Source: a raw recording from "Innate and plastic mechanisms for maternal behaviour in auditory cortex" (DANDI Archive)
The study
The authors image calcium in excitatory or inhibitory neurons of the auditory cortex of female mice while playing pure tones, pup distress calls or calls changed in tempo. They ask how much of the cortex's sensitivity to pup calls is innate and how experience with pups and oxytocin shape it.

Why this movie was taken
It is one of many recordings collected to compare cortical responses before, during and after co-housing with a mother and litter; it was not chosen for what it shows. Mouse NV115 (C57BL/6) was a virgin female, co-housed and tested for retrieval every 12 h, imaged here when she had just begun to retrieve pups. Pure tones were played, but sound times are not stored. One grey panel: in vivo two-photon imaging of a calcium indicator (type not recorded) in excitatory neurons; brighter means more calcium, which rises with firing. The excerpt lasts 59.14 s (232 frames, 3.9 per s), from raw frames 466-699 of 2380. It is a 3-frame running mean (0.8 s), lightly smoothed, with fixed contrast and gamma 0.7. Motion and bleaching are uncorrected, so shifts of the tissue can also change brightness. Scale and orientation are unknown.

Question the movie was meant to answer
Do excitatory neurons in auditory cortex change their calcium signal during a session of pure tones at this stage, and if so which ones and when?

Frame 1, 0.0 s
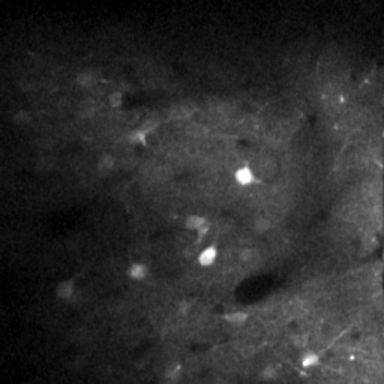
These are excitatory neurons of a living mouse's auditory cortex, which turn sound-driven input into spikes. When such a cell fires, voltage-gated channels let calcium in, the indicator binds it and the soma brightens; pumps and buffers then clear the calcium more slowly, so each burst outlasts its spikes. In awake mouse auditory cortex, a given pure tone drives only about a tenth of layer 2/3 excitatory cells (PMC9347310). This virgin female has just begun to retrieve pups, so the recording asks how her cortex handles simple tones at a stage when experience and oxytocin may be reshaping its responses to pup calls (oxytocin promotes such plasticity in virgin auditory cortex, PMC8387235).

At the start, a few somata stand out strongly, two near the middle and one close to a bright, thin process, while several others are only faintly above the surrounding neuropil, the mesh of dendrites and axons. The most intense cells appear filled throughout, but the brightest saturates the display, which would hide a dark nucleus. They may hold high calcium from recent firing; heavy indicator expression or poor health could look the same, and a single frame cannot separate these. The dark oval with its shaded extension is probably a blood vessel, whose lumen lacks indicator and whose blood absorbs light. Only changes in individual cells relative to their neighbours will reveal firing.

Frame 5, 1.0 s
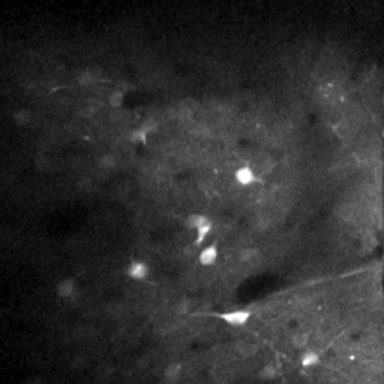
The spindle-shaped neuron beside the vessel probably fires a burst. Its soma brightens about threefold over the second, and a thin process on one side and a long one passing the vessel become visible with it, as expected if back-propagating spikes open calcium channels in its dendrites as well as its soma. The small wedge-shaped cell in the central pair more than doubles at about 0.5 s, just before the spindle cell's steepest rise, and the soma farther left also brightens, so three cells become active within the same second. The large soma just below the pair dims slightly, as it would if it were already clearing calcium from an earlier burst.

Tissue movement is a weaker explanation. The vessel and the small dark gaps elsewhere stay in place with nearly the same contrast, and neighbouring somata change in opposite directions, whereas a shift would tend to alter many structures together. Small movements in depth cannot be ruled out from one plane. Averaging over 0.8 s blurs the true onsets, and a slow decay with a fixed outline would confirm firing. A tone response cannot be assigned without sound times.

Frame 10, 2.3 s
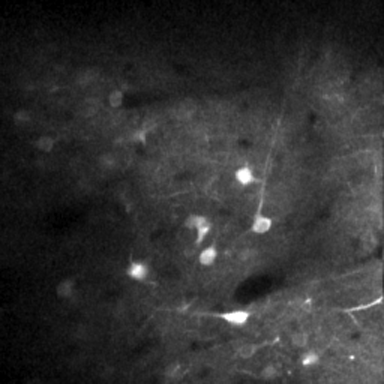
A pyramidal-like neuron between the central pair and the vessel probably fires a burst. Its soma more than triples within about half a second around 2.0 s, first as a faint disc, then as a ring around a darker nucleus. A cytosolic indicator gives that pattern when calcium rises in the cytoplasm around a nucleus that holds little of it. Its probable apical dendrite brightens with the soma, within the time resolution along its whole visible length. It seems to lengthen only because its dim far end takes longer to rise above the background. Back-propagating spikes cross a dendrite in milliseconds and would load it almost at once, as seen here.

A second ring-like soma below the vessel rises weakly at about the same time. The spindle neuron stays intensely bright as the process past the vessel fades, the soma to the left keeps brightening, and the wedge-shaped and lower central somata begin to dim. The vessel and dark gaps hold their places, so calcium explains these opposite changes better than movement. The cells rise at different moments over two seconds, and without sound times none can be called a tone response.

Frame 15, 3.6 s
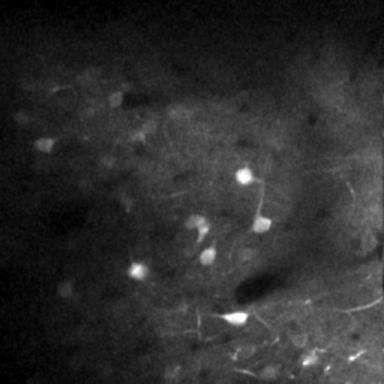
The pyramidal-like neuron passes the peak of its burst and starts to clear calcium. Its soma is brightest near 2.8 s and falls slightly by 3.6 s, while its apical dendrite fades first, the dim far end dropping below the background before the part near the soma. In other pyramidal neurons the indicator signal also rises and falls more slowly in the soma than in the dendrites (PMC6974354). Its ring fills in as calcium falls in the cytoplasm, or as calcium reaches the nucleus.

The spindle neuron stays intensely bright, its display still saturated, so a modest decay would be hidden. Most of its long process has faded, as a thin branch would after a burst. The wedge-shaped and lower central somata keep dimming with their outlines fixed.

One faint soma at the far edge of the field brightens about fourfold from 2.6 s and peaks near 3.3 s, while its neighbours change little; it probably fires a burst of its own. Fine neurites also light up below the spindle cell, from unseen somata or passing axons. The blood vessels keep their positions, so large movement is unlikely.

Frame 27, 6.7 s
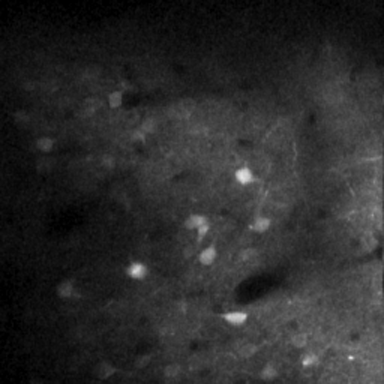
Several neurons are now clearing calcium after their bursts. The pyramidal-like neuron's soma loses about half its rise in little more than two seconds, in a smooth decline with its position fixed. The wedge-shaped cell, the soma below it, the spindle neuron and the edge soma that rose earlier all fall in the same gradual way, each from its own starting time. Even the brightest soma, no longer saturated, drops by about a quarter. Such staggered decays are what pumps and buffers would give after separate bursts, while a shift in depth would not give each cell a smooth fall with its own timing.

The stretch where the pyramidal-like neuron's apical dendrite runs brightens again at about 5 s while its soma keeps falling. This could be a local dendritic calcium event, which is rare compared with events shared across the dendrites in other pyramidal neurons (PMC6974354), or another neurite running alongside. The neuropil brightens broadly at the same moment, so scattered dendritic or axonal activity is likely. The spindle neuron also shows a small branched process toward the vessel, then loses it. No large soma fires anew.

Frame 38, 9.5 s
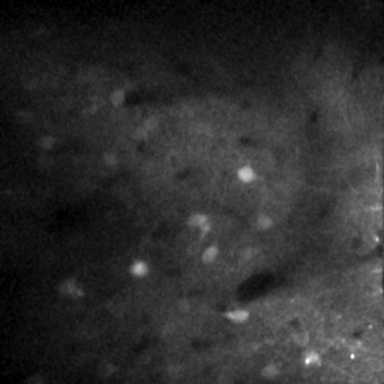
A neuron below the vessel, near a steady bright punctum, probably fires a modest burst. Its soma brightens by about half between 7.5 and 8.2 s, and two thin dendrites light up beside it, one running toward the punctum. By 9.5 s the dendrites have mostly faded while the soma stays bright, as expected because a soma clears its calcium signal more slowly than thin branches. The soma shows a bright patch with an arch around a darker centre, probably cytoplasm around its nucleus. The nearby dark gap and the punctum keep their places through the rise, so calcium explains it better than a change of section.

The other active cells keep decaying. The pyramidal-like neuron has become a faint, round soma with its dendrite below the background. The spindle neuron and both bright central somata dim smoothly without new onsets. Their shared dimming follows bursts that began at different times, so it need not reflect movement. The field does jog slightly sideways near 9.5 s, which could soften fine detail but not produce the earlier rise. No tone response can be claimed.

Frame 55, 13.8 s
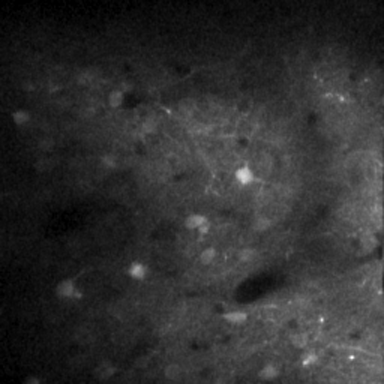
The brightest soma begins to light up again at the end of this interval, probably with a new burst. It has been dimming steadily, then rises by about a third between 13.1 and 13.8 s as short dendrite stubs appear on it and a lacework of fine processes lights up around it. Its own dendrites may supply part of that lacework if back-propagating spikes load them; axons or dendrites of other active cells probably supply the rest, including the beaded fragments in a distant patch.

Two somata at the far edge, away from the vessel, also fire. Both start near 10.2 to 10.5 s; one roughly triples by 11.5 s and then decays, and the other brightens less, with a thin process lit on each side. They rise close together, but with no sound times this cannot be linked to a tone.

The pyramidal-like neuron, the spindle neuron and the soma near the punctum keep losing calcium smoothly, the first almost down to the neuropil. The blood vessels and dark gaps hold their places and contrast, so this network is changing its calcium rather than sliding through the plane.

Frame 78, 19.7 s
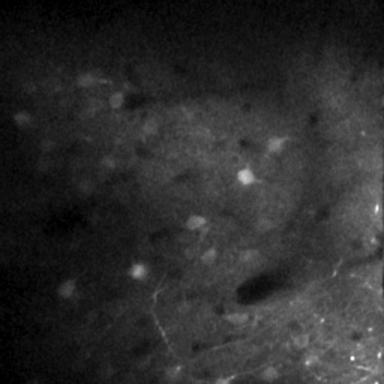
The brightest soma fires again, and a neuron just beyond it follows with two bursts of its own. The brightest soma peaks at about 14.6 s, having regained more than half of the brightness it had lost, and then takes about four seconds to lose half of this rise. A cell that rises and decays again is not simply overfilled with indicator. Its neighbour's soma and branches emerge at 14.3 to 15.1 s, dim, then brighten further by 18 s with a beaded dendrite toward the bright soma and a long curved process on the other side. By 19.7 s these processes have largely gone while the soma remains, as expected from slower clearance in the soma. The two cells rise within half a second of each other at first, but only the neighbour shows the second rise.

Neurites flare below the vessel at 16.9 s, and a branched process emerges near the bright soma farther left by 19.7 s, not in step with these cells. They may be dendritic or axonal calcium events from cells whose somata lie outside the plane. The vessel and dark gaps keep nearly the same place, so large movement is unlikely. No event can be tied to a tone.

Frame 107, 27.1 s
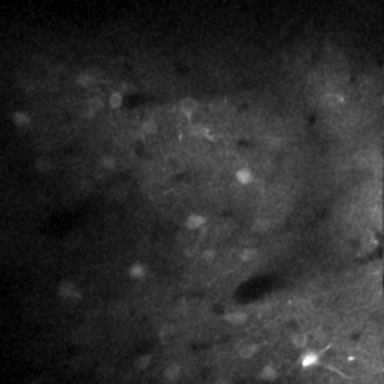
The neuron below the vessel, next to the steady bright punctum, fires a strong burst. Its soma is a modest patch at 21.0 s, brightens by 22.3 s and is intense by 23.6 s, when two thick dendrites, one long and straight, are bright with it. The dendrites then fade and shorten toward the soma while the soma stays very bright to 27.1 s. The dendritic signal clears sooner than the somatic one in other pyramidal neurons (PMC6974354), so this order fits firing. The rise takes longer than the 0.8 s averaging, suggesting repeated spikes.

A ring-like neighbour rises in two steps, at about 21 and 23.5 s, with a process lit beside it; its dark nucleus within brighter cytoplasm suggests a healthy cell with calcium rising in it. A soma at the far edge away from the vessel brightens near 22 s and then decays. The vessel, the punctum and the dark gaps beside these cells barely shift, which makes a change of depth a poor explanation.

The brightest soma and the neuron beyond it sink steadily, as decaying transients would. The onsets are spread over about three seconds, with no common moment that would suggest a shared tone response.

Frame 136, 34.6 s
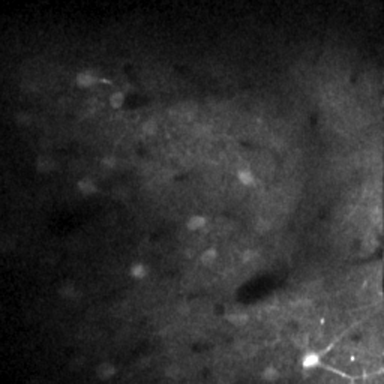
The neuron beside the steady punctum fires again. Its soma and dendrites dim between 28.4 and 32.0 s, then recover by 33.3 to 33.8 s and are intense at 34.6 s. The same two dendrites light up along much the same length as in its first burst, while the punctum and vessel hold their places, so a second burst fits far better than drift. A bright stretch where the lower dendrite runs appears at 32.0 s while the soma is still dim. Local dendritic calcium entry could come first, but it may be another cell's neurite.

At about 28.5 s fine neurites flare in many places, the neuropil brightens broadly, and three well-separated somata on the side away from the vessel rise within about half a second of 28.9 s, then decay over about three seconds. This looks like a brief spell of shared activity. The stretch where the pyramidal-like neuron's apical dendrite runs joins in while its soma stays flat, perhaps a local dendritic event or a passing neurite.

A soma at the far side, beside a ring-like neighbour, rises between 30.7 and 32.0 s with a short thick process. Its neighbour barely changes, which favours firing. Without sound times, none of these rises can be linked to a tone.

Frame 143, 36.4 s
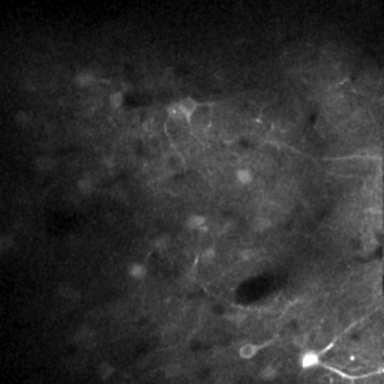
Several excitatory neurons become active within about a second, the most nearly shared activity so far. From 35.3 s, two adjoining somata brighten with curving dendrites, and a long neurite running to the far edge lights up with them. A faint soma left of the central pair rises at about 36.0 s, and by 36.4 s a ring-like neuron below the vessel stands out with a thick dendrite, its dark nucleus showing healthy cytosolic indicator. A thin process also shows near the central somata, and the neuropil brightens broadly. Spikes that load somata and dendrites together would give this picture, and a common input could recruit the cells within a second.

A small tissue shift may contribute, because a few dark gaps become less distinct at this moment, but the vessels stay in place and the cells brighten at slightly different times. The second bright punctum fades by 35.8 s; it had brightened only briefly, so it is probably a neurite or bouton losing calcium rather than a structure leaving the plane.

The neuron beside the remaining punctum stays intense with both dendrites bright. Without sound times, this cluster cannot be assigned to a tone.

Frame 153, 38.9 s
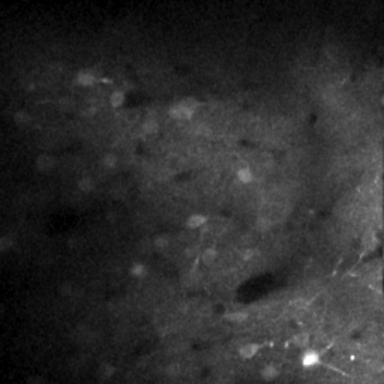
The neurons that lit up around 36.4 s are now clearing calcium, and no clear new somatic burst follows. Fine neurites near the central somata and at the far edge are sharpest around 36.9 to 37.1 s, then largely vanish by 38.1 s. The two adjoining somata lose their curving dendrites and fade to a soft patch. The ring-like neuron below the vessel peaks near 36.8 s, then loses half its rise in about 1.5 s; its thick dendrite fades and its ring fills in as the cytoplasm dims toward the level of the nucleus. The faint soma left of the central pair also decays. Dendrites fading before somata, at much the same places as before, fit calcium clearance after the shared activity.

A row of beads beside the ring-like neuron appears by 38.9 s, perhaps a winding process cut at several points or an axon with boutons.

The neuron beside the punctum stays intense as its dendrites thin and shorten. The saturated soma could hide a modest decay, so its second burst is probably ending more gradually than its dendrites suggest.

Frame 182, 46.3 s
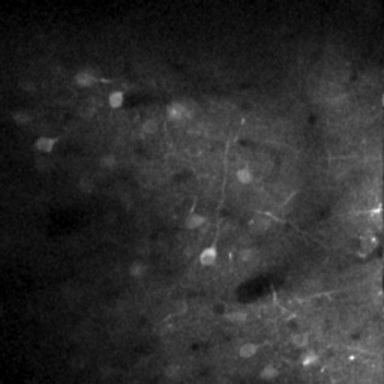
Individual excitatory neurons fire one after another, with some of the clearest calcium transients so far. A soma on the side of the field away from the main vessel jumps from a dim disc to an intense ring by 40.2 s, with a thin dendrite, then loses half its rise in about three seconds in the same place. Its neighbour barely changes: a fast rise and slow decay expected of a burst.

The ring-like neuron below the vessel fires again and peaks near 42.6 s, its bright cytoplasm outlining the dark nucleus. One of the two adjoining somata lights up once more from 44.2 s, with its curving process. At about 45.5 s the pyramidal-like neuron just below the central pair, bright when the excerpt opened, fires with a long apical dendrite, probably through back-propagating spikes. A soma at the far edge rises with it within a quarter second, so some onsets do coincide, though one such pair among many events may be chance.

The neuron beside the punctum finally dims over several seconds, supporting its second burst. The vessel, punctum and central somata stay put. Most onsets are staggered and show no shared tone response.

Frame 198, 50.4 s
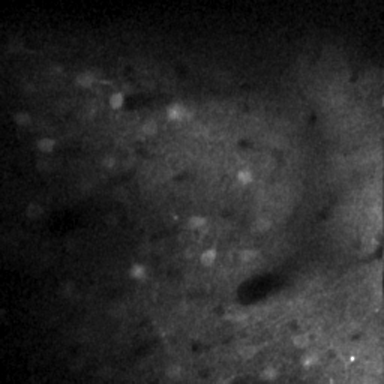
The pyramidal-like neuron below the central pair is clearing calcium after its burst. Its long apical dendrite dims by 47.1 s and is nearly gone by 48.4 s, while the soma takes nearly three seconds to lose half its rise and stays in place as its ring contrast weakens. In other pyramidal neurons the somatic signal also decays more slowly than the dendritic one (PMC6974354), so this order fits a decaying transient.

Other elements follow at different times. The soma near the upper edge that lit up at about 45 s rises again near 48.3 s, and its curved process and the long neurite running to the far edge peak with it, then fade within about two seconds. The same three lit up together before, so they probably belong to one cell or to partners driven together. A separate soma, well away from the vessel, roughly doubles between 47.6 and 49.0 s and begins to decay, probably after a small burst.

By 50.4 s almost no fine processes remain and the neuropil is close to its dimmest. The vessels and dark gaps are unchanged, so the network has probably gone quieter rather than moved. The staggered rises still show no shared tone response.

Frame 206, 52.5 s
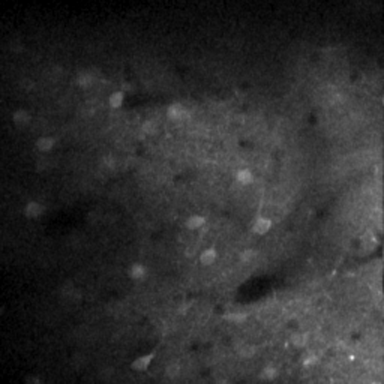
Two well-separated pyramidal-like neurons fire almost together as the whole neuropil brightens. One, between the central somata and the vessel, the cell that fired at about 2 s, is a faint disc until 51.7 s, then by 52.2 s a bright, angular cell body with a darker centre and a thin apical dendrite. The other, at the far edge below the central somata, goes from near invisible to a bright tapered soma with a dendrite over the same half second, reaching about three times its earlier brightness. Spikes back-propagating into the dendrites would brighten soma and dendrite together. The first cell's rise is much weaker than its burst at the start, so it probably fires fewer spikes.

A beaded process beside the vessel, perhaps an axon with boutons, rises earlier, from 51.2 s, and a soma on the side away from the vessel brightens more gradually from about 50.8 s. After the quiet spell at 50 to 51 s, these rises look like activity returning across the network. The tissue shifts only slightly sideways and the main vessel and dark gaps stay in place, so movement is a weak explanation. Without sound times, the paired onset cannot be called a tone response.

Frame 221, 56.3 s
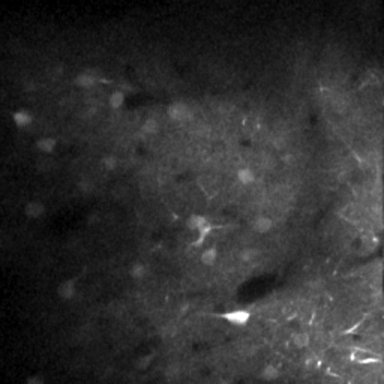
The spindle neuron beside the vessel fires a strong burst. One of its long processes is already visible at 52.9 s while the soma is still a faint patch; the soma then brightens by 53.3 s and is intense by 54.3 s. Two long processes are lit by then, one skirting the vessel toward the far edge. Dendritic signals rise faster than somatic ones in other neurons (PMC6974354), which could explain this order, although dendritic input leading the spikes is possible. The processes fade while the soma stays bright, and the same outline appeared in its burst at 1.0 s.

The paired pyramidal-like neurons fade within about two seconds with their positions fixed, so both look like brief bursts. A soma at the edge away from the vessel rises in steps from 53.4 s and holds.

At about 55.9 s the small wedge-shaped cell of the central pair, which fired at the start, lights up again with branching dendrites, while the soma above it changes little. Neurites also flare around the steady punctum and one joins it, so the punctum is probably part of a neurite; it stays in the same place. These onsets are spread over several seconds and show no shared tone response.

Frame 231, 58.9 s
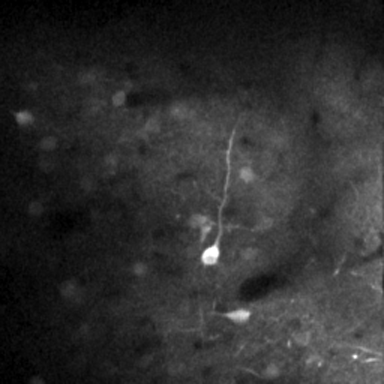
The pyramidal-like neuron just below the central pair fires what is probably a strong burst, rivalling the spindle cell's as the clearest event. It is the cell that was bright at 0.0 s and fired at 46 s. Its soma is a dim disc until 57.6 s, a bright ring by 58.1 s and intense by 58.9 s, well above its level at 46 s, so it probably fires more spikes this time. The long apical dendrite, the same one that lit up then, is already visible along most of its length at 58.1 s and brightens with the soma, as expected if back-propagating spikes load it almost at once. Oblique branches also appear, and fine processes below the soma may be its basal dendrites or axon.

Meanwhile the spindle neuron dims with its outline nearly fixed, supporting calcium clearance after its burst. The wedge-shaped cell in the central pair fades slowly and loses its finer branches. The tissue slides slightly sideways over these seconds, but by far less than a soma's width, and the vessel and neighbouring somata change too little to explain this rise. No shared tone response is evident.

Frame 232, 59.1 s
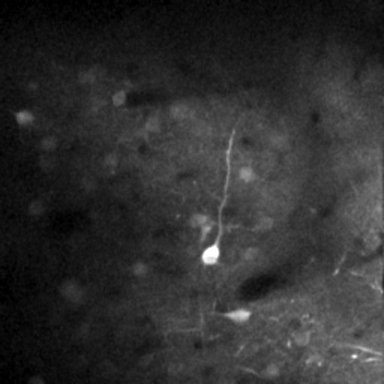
The pyramidal-like neuron is still at or near the peak of its burst, and nothing else changes clearly in this last quarter second, most of which the running average shares with the previous frame. Its soma stays intense and looks slightly more evenly filled, though it saturates the display. The far tip of the apical dendrite and its oblique branches may be a little fainter, but the difference is too small to count as decay, and the excerpt ends before the burst can be followed down. The spindle neuron holds its shape and remains moderately bright, so its soma is probably still clearing calcium.

Across the excerpt, most of the somata that can be traced have a calcium rise at some point, several of them more than once, but only a few are strongly active at any moment. Their onsets overlap no more than independent cells' would by chance. This fits sparse firing spread across the population, as in other auditory cortex recordings, but without sound times neither tone-driven nor spontaneous firing can be assigned, and small movements could still affect the weakest events.

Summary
Spikes in auditory cortex excitatory neurons open calcium channels in soma and dendrites; slower clearance makes bursts last seconds. Two central somata and the neuron beside the steady punctum start bright and decay. The wedge-shaped cell and the spindle neuron beside the vessel fire by 1 s, and a pyramidal-like neuron nearer the vessel at 2 s, with its apical dendrite. The brightest soma dims, fires again at 14 s, then decays. The neuron beside the punctum fires weakly at 8 s and strongly at 22-24 s and 33-35 s. A far soma fires at 40 s and the ring-like neuron at 36 and 42 s. The pyramidal-like neuron below the central pair fires at 46 s and, more strongly, at 58-59 s, lighting the same apical dendrite. The spindle neuron fires again at 53-54 s and the wedge-shaped cell at 56 s.

Blood vessels and dark gaps keep their places and contrast throughout, and sideways shifts stay within about a fifth of a soma's width. Sharp rises with decays taking roughly 1.5 to 6 s to halve, each on its own schedule, therefore fit firing far better than movement in depth.

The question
Yes for change, no for cause. Of 24 somata that could be traced, about 20 have at least one calcium rise, though cells that never fire may be too dim to trace. Typically about three are strongly active at once. The clearest are the neuron beside the punctum, the spindle neuron, both pyramidal-like neurons and the soma that peaks near 40 s. A few rises cluster, notably at 28.5 and 36 s, but the onsets coincide no more than expected by chance and show no regular beat. Without sound times, the movie cannot show whether tones caused any rise. Auditory cortex is also active spontaneously (PMC6968873). Another recording of this same field, made at an earlier stage while pitch-shifted pup calls played, shows the same central cells and the spindle neuron rising and decaying, so such transients are not specific to tones or to early retrieval.

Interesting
Bright cells were not permanently bright. The most intense soma at 0.0 s fell, fired again at 14 s and fell again, and in the earlier recording it also rises and decays. This argues against poor health or heavy expression as the cause of its brightness (fairly sure). Calibrated traces beside a calcium-independent marker would test this.

Long dendrites lie within the image, and the two apical-like dendrites run in similar directions. The plane may cut obliquely across the cortical column, so cells could come from different depths (moderately sure). A z-stack would show this.

Some neurites flared without their soma. The stretch along one apical dendrite brightened at 5, 14 and 28.5 s while the soma at its base fell or stayed flat. This could be local dendritic calcium, which is rare in other cortical pyramidal cells (PMC6974354), or a neighbour's process (unsure). Fast volumetric imaging of sparsely labelled cells, aligned to tone times, could separate these.

